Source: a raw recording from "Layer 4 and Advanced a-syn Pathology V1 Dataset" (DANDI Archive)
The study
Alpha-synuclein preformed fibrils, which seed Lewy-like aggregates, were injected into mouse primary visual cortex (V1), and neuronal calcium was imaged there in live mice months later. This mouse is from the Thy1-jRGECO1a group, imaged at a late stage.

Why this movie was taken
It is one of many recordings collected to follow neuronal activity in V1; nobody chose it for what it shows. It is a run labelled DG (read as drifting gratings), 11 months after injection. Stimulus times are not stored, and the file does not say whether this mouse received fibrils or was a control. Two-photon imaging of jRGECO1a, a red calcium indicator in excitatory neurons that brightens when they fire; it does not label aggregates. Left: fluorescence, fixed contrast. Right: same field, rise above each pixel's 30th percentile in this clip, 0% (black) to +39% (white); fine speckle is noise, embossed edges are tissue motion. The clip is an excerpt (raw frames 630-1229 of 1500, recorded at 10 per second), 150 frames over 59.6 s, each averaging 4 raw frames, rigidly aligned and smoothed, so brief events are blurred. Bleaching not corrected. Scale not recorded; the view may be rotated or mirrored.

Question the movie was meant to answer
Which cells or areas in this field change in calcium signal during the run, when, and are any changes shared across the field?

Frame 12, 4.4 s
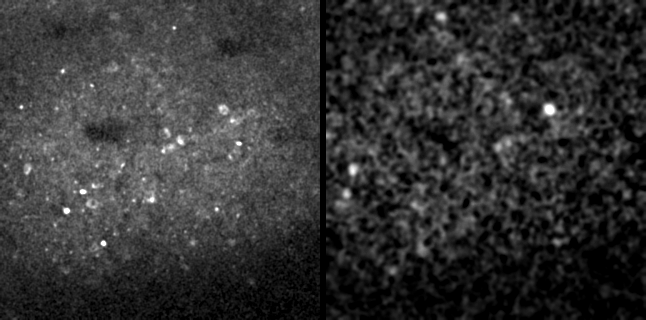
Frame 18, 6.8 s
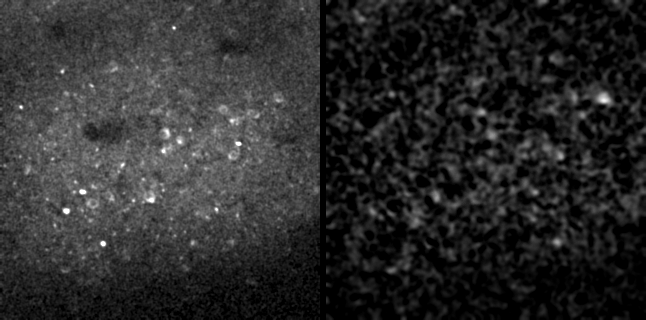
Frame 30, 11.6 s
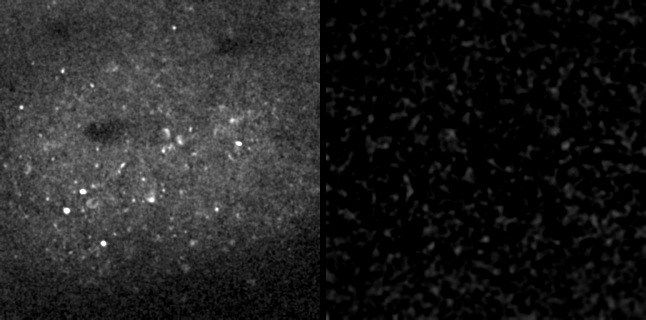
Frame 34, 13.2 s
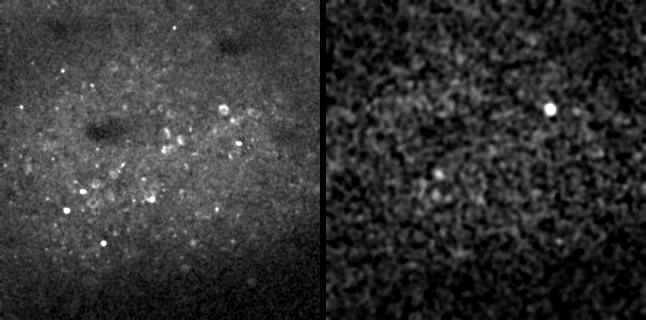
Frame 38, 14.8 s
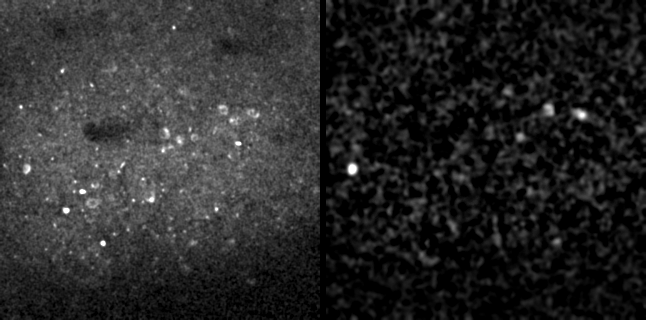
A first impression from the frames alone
One neuron, given several names in the notes, fires near neuropil peaks but only on some cycles. The same position brightens at 1.6, 13.6, about 17.6-18.4, 33.6-34.0, 42.0-42.8 and 45.6 s, and weakly at 57.6-58.0 s. The notes described it separately as a neighbour, a cell among puncta and a left-puncta cell. Nearly all these episodes sit at or just after a four-second neuropil peak, while it has no comparable strong response at the 5.2, 9.6, 21.6, 25.6, 29.6, 37.6, 49.4 or 53.6 s peaks. Regular timing with cycle-to-cycle selectivity is what an orientation- or direction-tuned cell would show under shuffled gratings. That would be a stronger somatic link between the rhythm and vision than the neuropil alone, but it is inference without stimulus times.

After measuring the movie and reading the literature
One visual neuron answers only some four-second cycles
In a mouse whose visual cortex brightens about every four seconds during what is probably a moving-stripe display, one neuron flashes strongly on 6 of 15 cycles at nearly the same moment in each, which an ordinary tuned or an ordinary unreliable visual neuron would both do.

The test that would settle this, sorting responding cycles by grating direction, cannot be run: stimulus times are not stored. What follows supports a timed neuron, not a demonstrated tuned one.

A neuron just right of the bright left puncta (x 95, y 184) flashes repeatedly, and the events filed under several names are the same cell: in 6 of 6 strong events the centre of the rise stays within about 2 px. It is not the static ring 20 px below. After neuropil subtraction it rises 30-51% at about 2, 13.6, 18, 34, 42.4 and 46 s, where random disks rarely exceed 21%. The event at 57.6 s (19%) is weak, small bumps at 30 and 40.4 s belong mostly to a neighbour, and one bump at 20.4 s is its own but off the beat.

The whole field brightens every 4.03 s. That beat appears in 5 of 5 drifting-grating runs from three mice and not in the one spontaneous run. It is larger in bright tissue than in the dark corner, so mostly not stray screen light, though a small leak is not excluded. A stimulus cycle is inferred. With automatically detected events the cell is locked to it (vector strength 0.91, p=0.0018). It is one of 2 locked cells of 6 tested here, and 16 of 54 across the grating runs against 2.7 expected. The spontaneous run had no cell with enough events, so it cannot serve as a control for this.

The cell is strong on 6 of 15 cycles, unrelated to field strength (Spearman 0.12). Tuning predicts that; so does an unreliable neuron, and V1 somata are known to be less reliable than neuropil (PMC5519560). Two results went against tuning: strong and weak cycles do not form separate groups beyond chance (p=0.15), and an apparent 8-cycle repeat failed correction (p=0.078), was absent in the other grating runs and had a match in the spontaneous run. I put tuning at about 50%.

Processing: the four-frame averaging and smoothing blur events and hide exact onset, but cannot create a 4 s rhythm or one bright soma, and the spontaneous run, processed identically, has no beat. Clipping (about 1% of cell pixel-frames) slightly lowers peaks. The 60 s excerpt limits the count to 15 cycles. 

The observation is right, the link to the rhythm is good, the grating selectivity is untested, and nothing bears on alpha-synuclein. Grating-tuned Thy1-jRGECO1a neurons were described with the mouse line (PMC6181368), and no source paper was found. It is ordinary visual cortex behaviour.

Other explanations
1. Unreliable or state-dependent response to every grating, without tuning: about 38%. For: no significant gap in amplitude; V1 somata vary more than neuropil (PMC5519560). Cannot be separated from tuning with 15 cycles and no stimulus list. 
2. Spontaneous firing on phase by chance: about 8%. For: only 6 events, one off-phase bump, a cell chosen because it looked regular, and no usable spontaneous-run control. Against: p=0.0018 (about 0.01 after correcting for the 6 cells tested here). 
3. Neuropil bleed-through: under 3% (subtraction 0-1.2, no scaling with field). 
4. Several adjacent cells: under 3% for the strong events; true for the 29.6-30 and 40.4 s bumps. 
5. Motion or focus: under 2%. 
6. Screen light leak as the source of the rhythm: about 5% as main source. Amplitude is 1.8 counts in the dark corner and 9-10 in bright tissue, so mostly not additive, but rhythm is present in the dark corner and a small leak is not excluded. 
7. Synuclein effect: cannot be tested.

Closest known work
Nearest: PMC6181368 (opened, passages): Thy1-jRGECO1a V1 neurons respond to gratings in 8 directions, with single trials, preferred directions and orientation selectivity. Same indicator and area; differs in having stimulus times, many cells and no fibril study. Left as new: nothing beyond one more example in an 11-month fibril-study mouse of unknown treatment. 
PMC5519560 (opened, passages): in mouse V1, neuropil responses to gratings are stronger and more reliable than neighbouring somata. Same pattern as a regular neuropil beat with a soma that skips cycles; differs in indicators (OGB, GCaMP6s). 
PMC8643497 (opened, passages): alpha-synuclein-seeded mice, somatosensory cortex, raised activity and whisking responses; no V1 grating response in the passages read. 
PMC6448874 (not opened; abstract): orientation tuning in mouse V1 by two imaging methods.

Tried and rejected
Fixed stimulus sequence: lag of 8 cycles, p=0.000 by cycle shuffling but 0.078 with circular shifts corrected over lags; absent in 4 other DG runs; spontaneous run p=0.05 at lag 7. 
Two response groups (on/off cycles): gap p=0.15-0.16, not supported. 
Common rhythm phase from the start of each recording: phases differ (0.84, 2.20, 0.48, 3.79, 2.81 s), so stimulus onset is not fixed to recording start. 
Gain following field strength: no. 
Spontaneous run as control for cell locking: 0 usable cells.

